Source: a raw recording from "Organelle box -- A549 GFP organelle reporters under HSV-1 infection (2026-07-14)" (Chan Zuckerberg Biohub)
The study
Live A549 human lung adenocarcinoma cells, each well carrying one GFP-tagged organelle marker, were left uninfected or infected with mCherry-tagged herpes simplex virus 1 (HSV-1) at MOI 3 and imaged by spinning-disk confocal. For this marker there are 18 uninfected fields (wells A2, B2) and 32 infected fields (wells C2, D2).

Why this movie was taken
It is one infected field from well D2, part of a collection pairing organelle reporters with label-free, virus and DNA images; it was not chosen for its content. Top left: GFP labelled EDC4 (P-bodies), but the name is doubtful: the pattern matches ATG101 (autophagosome formation sites) on other plates. It is a maximum projection that may miss part of the cells' depth. Top right: label-free phase. Bottom left: viral mCherry, which fills infected cells. Bottom right: Hoechst (DNA). The last three are single planes. Six frames, at 0, 3, 6, 9, 12 and 15 h after virus addition; 0.351 µm per pixel. Fluorescence has fixed contrast with gamma 0.7; bright parts can saturate. Bleaching, drift and focus are uncorrected, and cells can move, divide or detach unseen between frames.

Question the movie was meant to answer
Do the GFP pattern, cell shape, mCherry signal and DNA stain change after virus is added, and if so when and in which cells?

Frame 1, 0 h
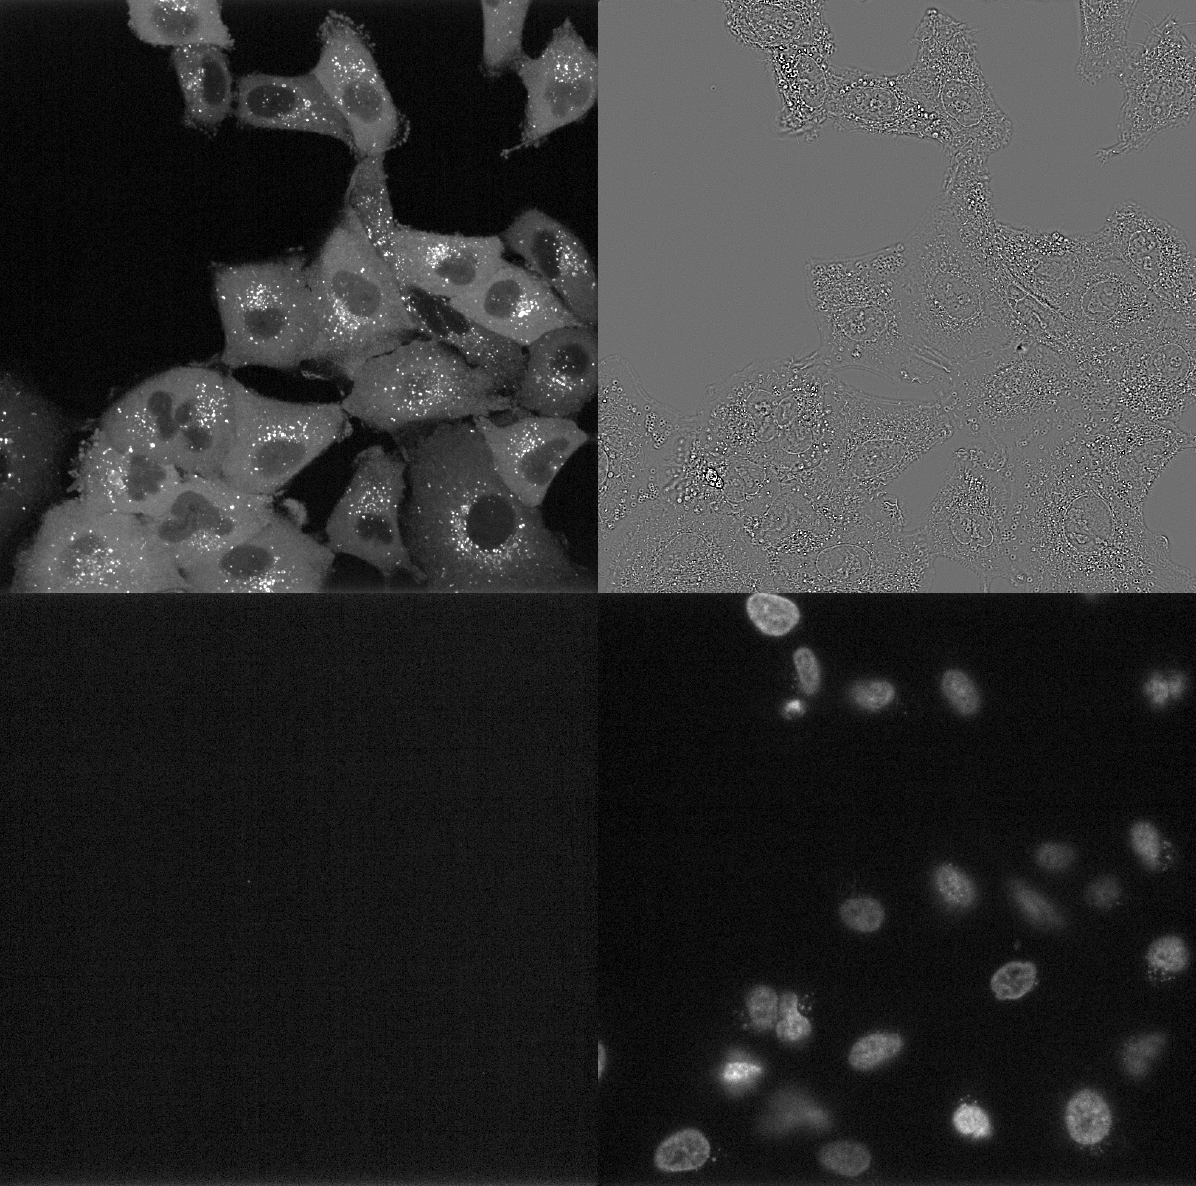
These A549 lung epithelial cells are still in their pre-infection state: virus has only just been added, and no cell shows viral mCherry, so no detectable viral product has built up. The cells are flat and spread in loose islands, with refractile granules around smooth-edged nuclei.

The GFP fusion is dissolved through the cytosol, largely kept out of the nucleus, and concentrated in dozens of puncta per cell. Many puncta crowd to one side of the nucleus, and in one large cell they ring it. P-bodies, where EDC4 helps strip caps from mRNA, are usually fewer and more scattered, so this layout fits ATG101 or another endolysosome-associated pool better, though location alone cannot settle it. ATG101 belongs to the ULK1 complex that starts autophagosomes.

Hoechst shows mostly oval nuclei with textured chromatin. A few are lobed or compact and bright, so abnormal nuclei here predate any viral effect.

In other work, HSV-1 delivers its genome to the nucleus, builds replication compartments that push chromatin to the margin, degrades mRNA through vhs and blocks autophagy through ICP34.5. Either identity of the marker could therefore respond. The test is whether puncta, shape and chromatin change in the cells that turn mCherry-positive.

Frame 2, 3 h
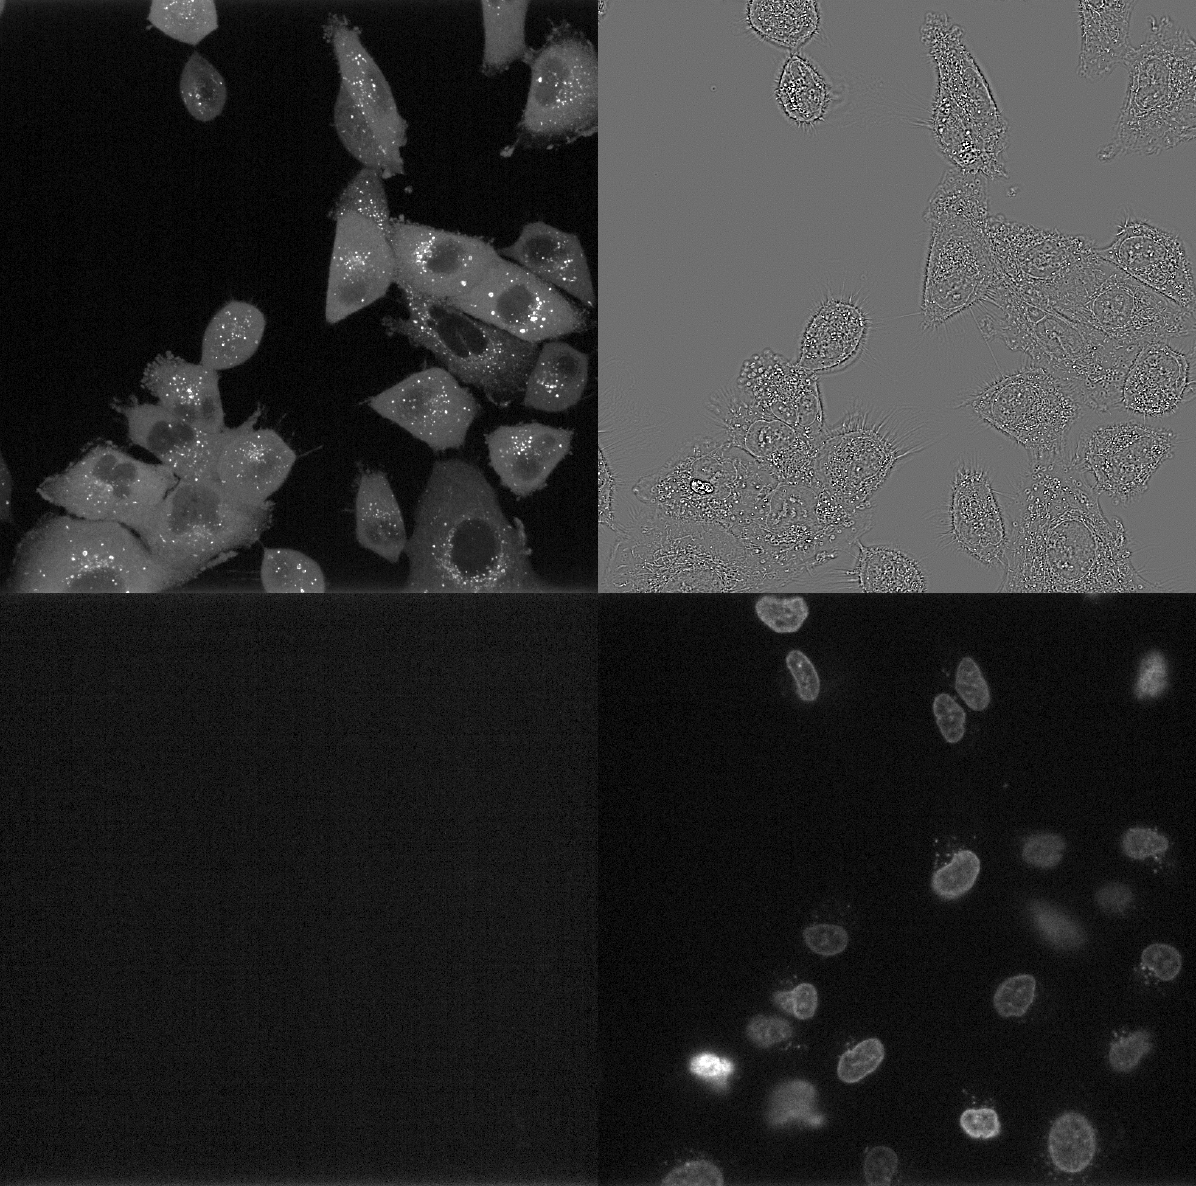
The cells are pulling in their edges and loosening from one another before any viral mCherry is detectable. Many that were broad and joined in islands are now smaller and tapered or rounded, with thin retraction fibres still attached where their margins had been, and cells cover about 38% of the field instead of 55%. Contraction outpacing adhesion would produce this. Uninfected cells imaged the same way do the opposite over these hours and spread into gaps, so imaging itself is an unlikely cause. Early infection is the likelier one, with mCherry lagging behind, although a handling effect of the inoculum cannot be excluded. The change is early: in HeLa cells HSV-1's visible cytopathic effect began at 8 to 10 h (PMC6249643). The response is uneven: the large cell with the perinuclear ring remains spread.

The GFP puncta persist, so the structures they mark have not been dismantled. In several retracted cells they are less clustered beside the nucleus, a loosening not seen in uninfected cells, and a few cells hold larger ones, perhaps from fusion or growth. Many nuclei now show a sharper Hoechst rim and smoother interior. Early chromatin rearrangement is possible, since uninfected nuclei change little here, but better focus than at 0 h in this single plane could contribute.

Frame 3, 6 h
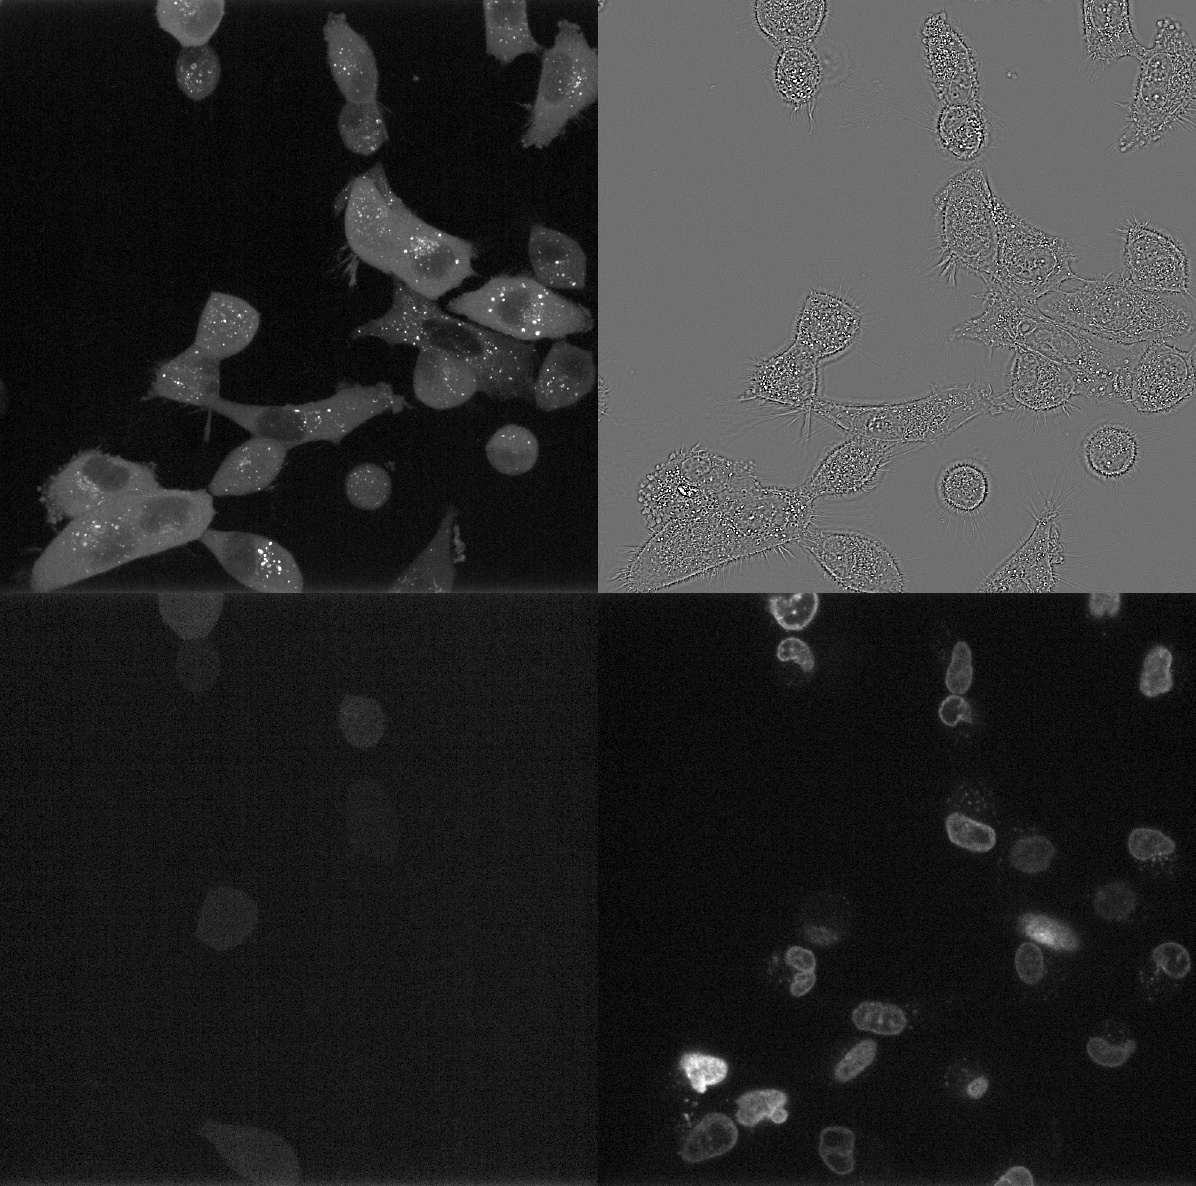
Viral gene expression has become detectable in a minority of cells: about six now carry faint mCherry spread through the whole cell body, while most neighbours show none. At MOI 3 most cells should receive virus, so this staggering probably reflects differences in dose and in how fast each infection advances. In Vero cells at MOI 5, onset of a viral mCherry reporter varied by more than 3 h between cells (PMC5671993).

Shape does not track mCherry closely within the field. Positive cells are rounded or tapered, yet two completely rounded cells below the central group are still negative. Cells now cover only about 29% of the field, whereas uninfected fields are still filling in, so rounding probably precedes detectable mCherry. The lower island is breaking up, one member stretching into a long bridge, and the large ringed cell has mostly slipped past the field's edge.

Several mCherry-positive cells have Hoechst concentrated in a rim or crescent around a dark interior, consistent with replication compartments displacing chromatin. About half of the negative nuclei also have a rim brighter than the centre, roughly two to four times the share in uninfected fields, so chromatin may move before the reporter can be seen. GFP puncta persist in positive cells, coarse and clustered in one, so early infection has not dissolved them.

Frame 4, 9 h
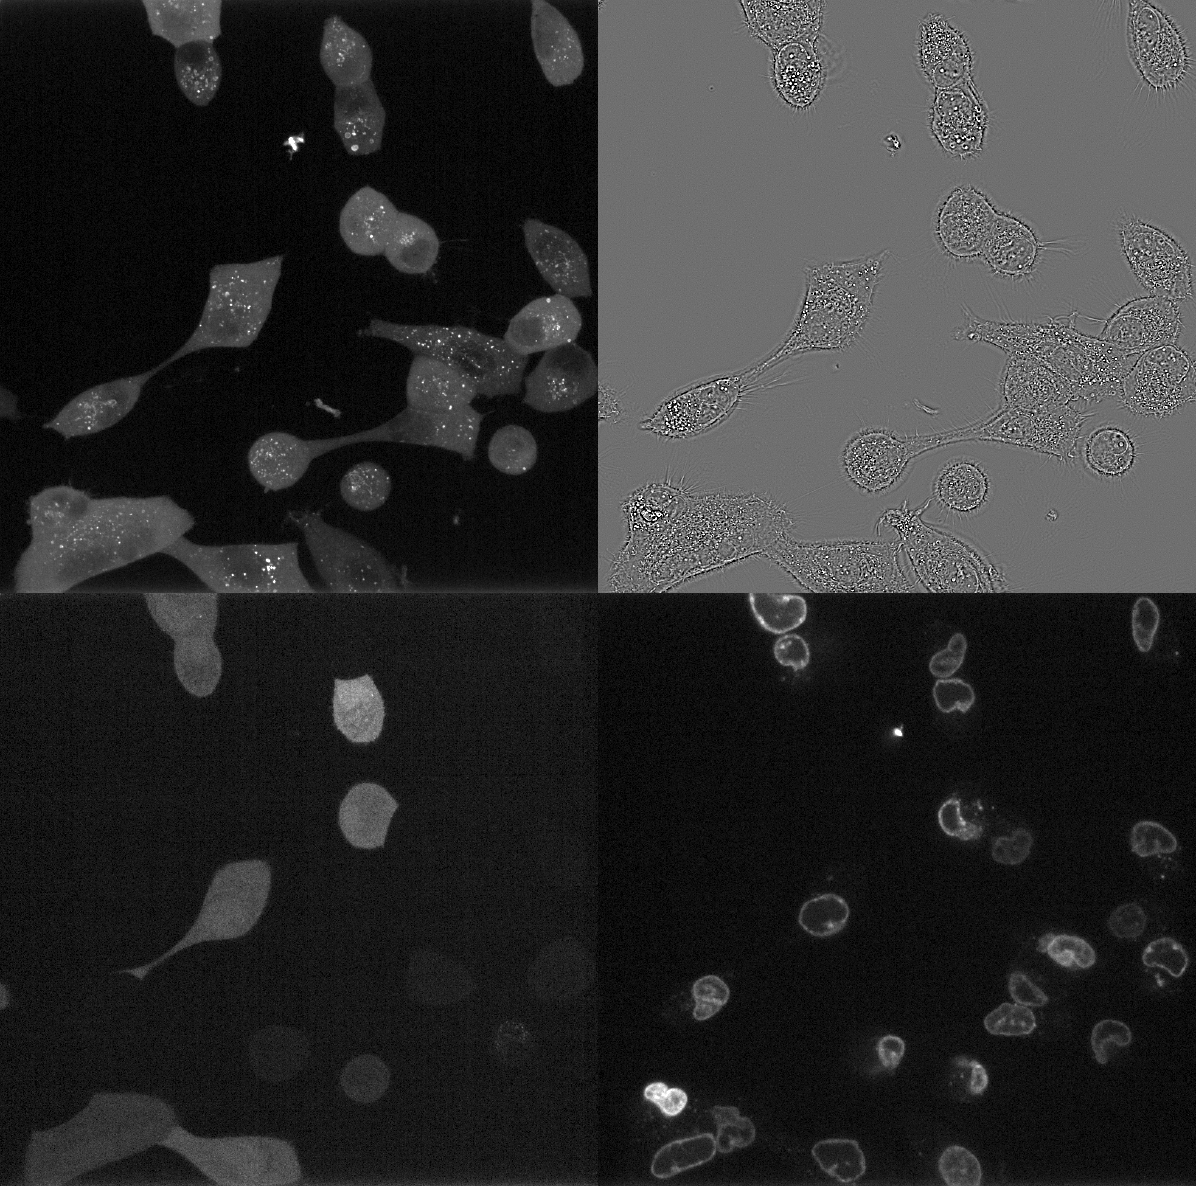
Viral expression is now rising in cells already positive and starting in new ones. About eight cells show clear mCherry, the strongest in the lower cell of the upper pair, and a few neighbours are faint. Of the two rounded cells negative at 6 h, one is now evenly positive, so rounding can precede detectable mCherry; the other shows speckles over a very faint diffuse signal, perhaps viral particles or vesicle-trapped protein in a cell just starting expression.

Shape remains a poor guide. The central pair has contracted together, yet only one member is positive, while the large lower cell stays spread despite expressing mCherry. A diamond-shaped positive cell has drawn out a tether, and its mCherry stops where the negative neighbour begins, so the cells probably do not share cytoplasm.

Hoechst forms a thin rim or crescent in most strongly positive cells, further supporting replication compartments displacing chromatin. Some right-hand cells with little or no mCherry have rims too, so margination probably starts before the reporter is detectable in this plane. GFP puncta persist in positive and negative cells alike. The negative member of the central pair still has a GFP-poor nucleus and a tight cluster beside it, features its positive partner has largely lost. In a large, dim, negative cell back at the field's lower edge, probably the ringed cell, the ring has dispersed. One lower-left cell has shrunk; it may be dying, though its nucleus has been among the brightest since the start.

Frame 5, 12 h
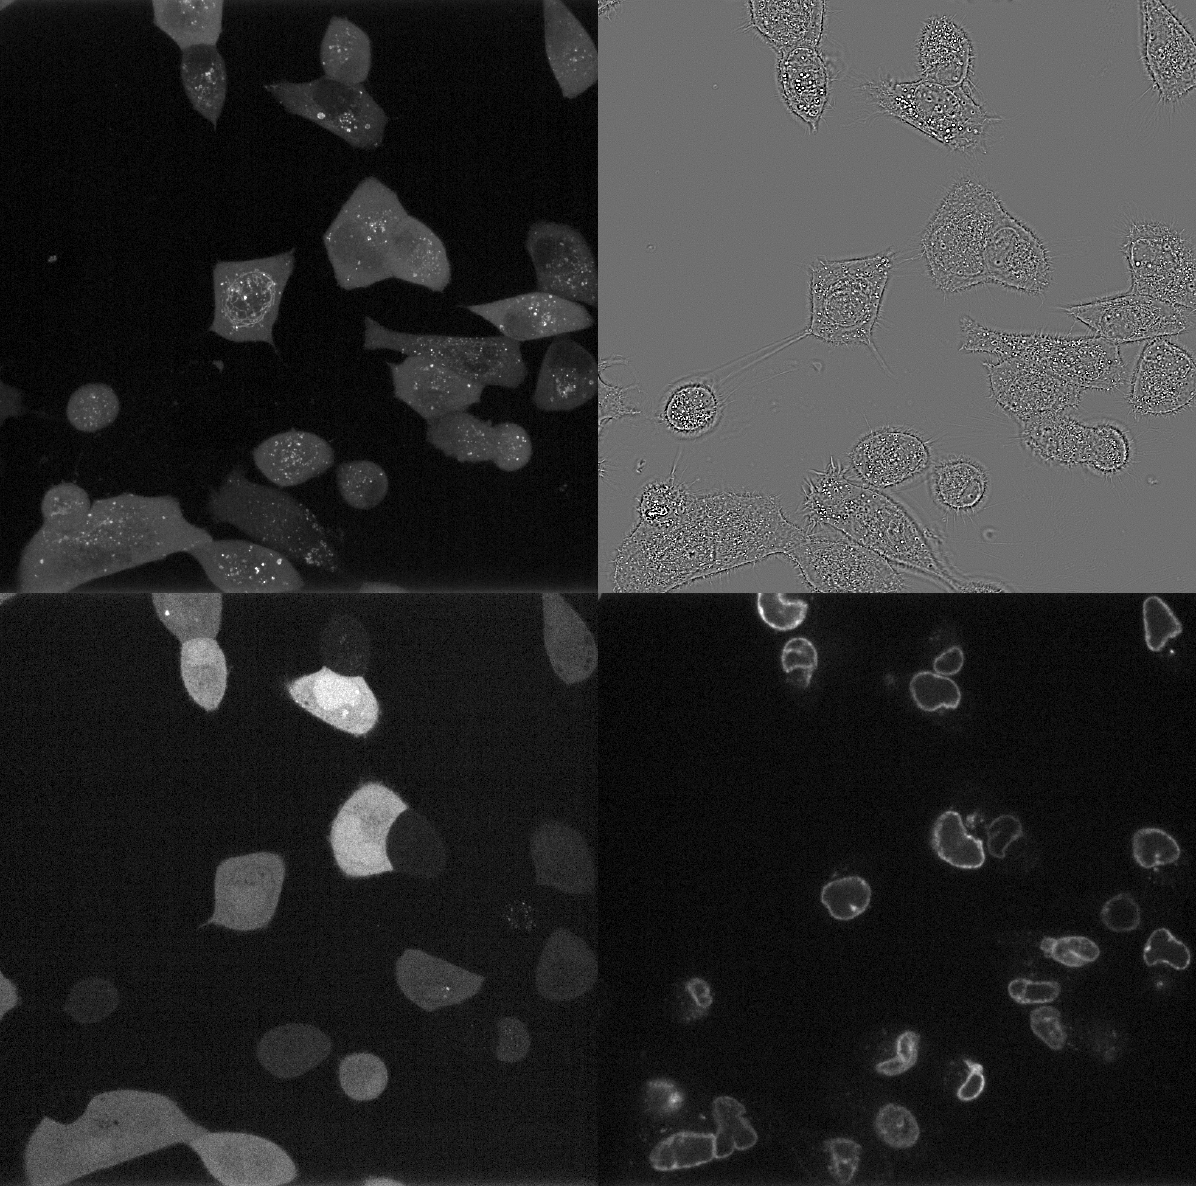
Infection has become the majority state: most cells now carry mCherry, and those already positive at 9 h are brighter. In the strongest, the lower cell of the upper pair, mCherry is now concentrated over the nucleus, with bright foci beside it, perhaps because the fusion partner is gathering at sites of viral replication or assembly.

Chromatin and expression advance together in some cells but not in lockstep. The previously negative member of the central pair gained faint mCherry as its textured nucleus became a thin Hoechst rim. In the same interval its GFP-poor nuclear area filled in and the GFP cluster beside it scattered. The upper-right cell, whose nucleus was already rimmed at 9 h, only now shows clear mCherry, and the tapered right-hand cell has a sharp rim but almost no diffuse mCherry. Two spread, still-negative cells retain textured chromatin. The central pair has flattened again despite infection, so the earlier retraction was partly reversible and not simply progressive viral rounding.

The diamond-shaped cell has retracted its thick tether, and its GFP has reorganised from scattered puncta into a mesh around the nucleus. This could reflect membrane remodelling or recruitment, but occurs in one cell only; other positive cells keep puncta. The shrunken lower-left cell remains mCherry-negative, so its apparent decline need not be viral.

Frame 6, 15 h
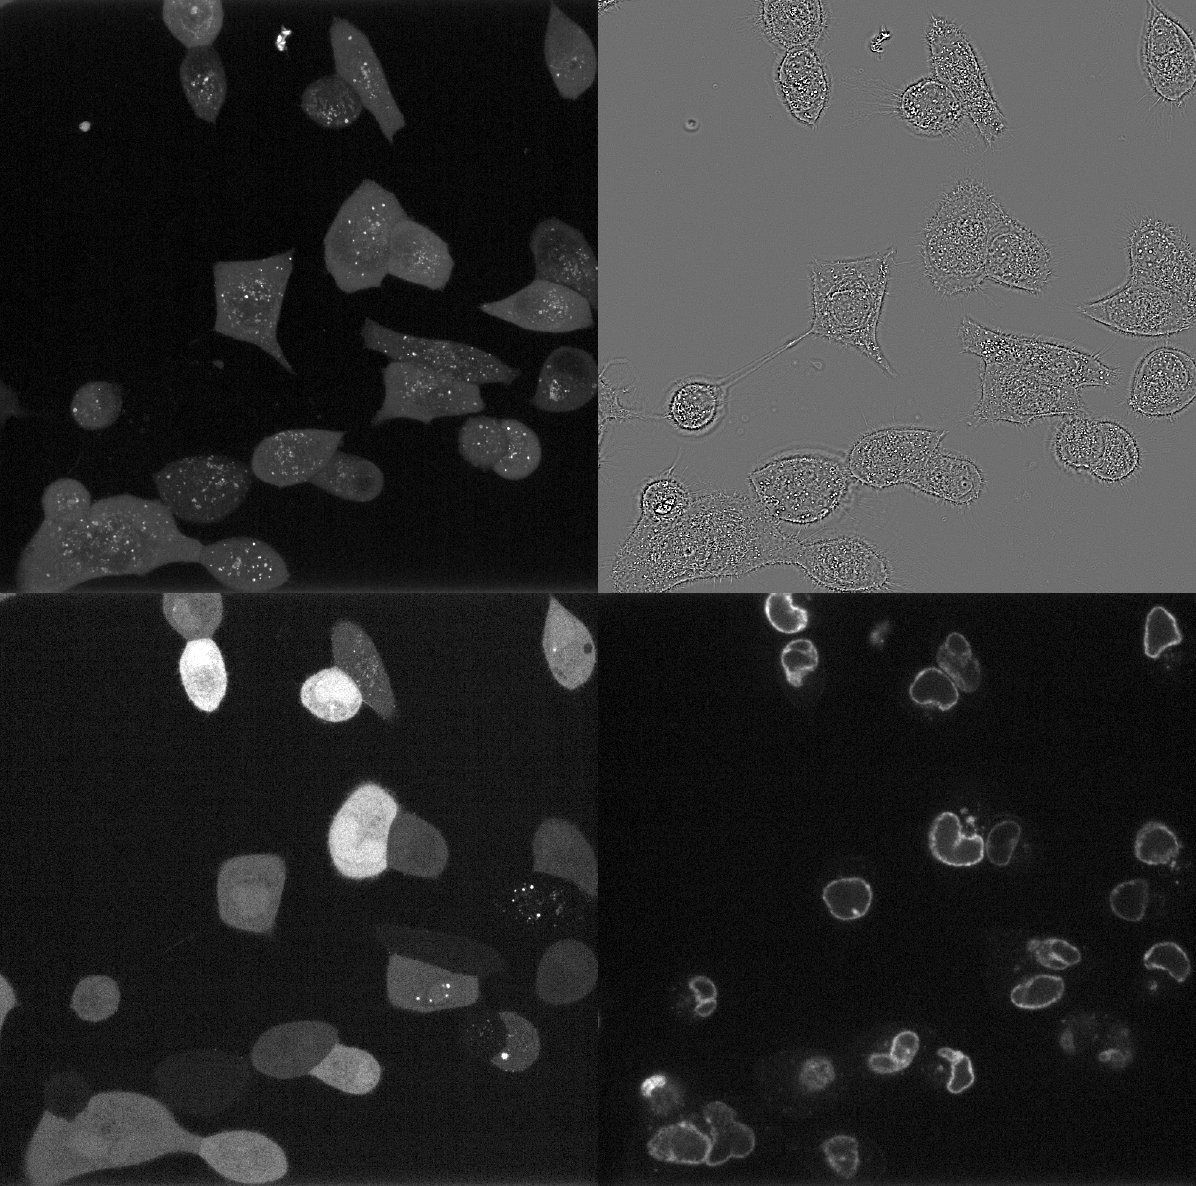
Viral expression keeps spreading and rising: nearly every cell now has at least faint diffuse mCherry, and the lower cell of the upper-left pair has brightened sharply. Cells remain intact and attached, so no lysis is visible.

Shape still does not follow viral load from cell to cell. The strongest expresser has rounded, its mCherry still concentrated over the nucleus, while its newly brighter partner has elongated. A formerly round positive cell has spread against its neighbour. The population nevertheless stays contracted, covering about a quarter of the field as it has since 9 h, while uninfected fields are about 90% covered.

The large, spread negative cell near the lower island has contracted into an oval and gained barely detectable mCherry while its chromatin stays textured, so it is probably early in infection. The shrunken lower-left cell is also faintly positive, so its decline preceded detectable expression without excluding infection.

The tapered right-hand cell holds brighter mCherry puncta but little diffuse signal, perhaps internalised virus or debris from neighbours.

The diamond-shaped cell's GFP mesh has returned to puncta, so that reorganisation was transient rather than a lasting viral effect. Across cells, GFP puncta show no loss per area of cell, but the nucleus no longer stands out as GFP-poor in most cells, as it did at 0 h and still does in uninfected cells. The fusion may be entering the nucleus, although in a projection cytoplasm above the nucleus of thick, rounded cells would also hide it.

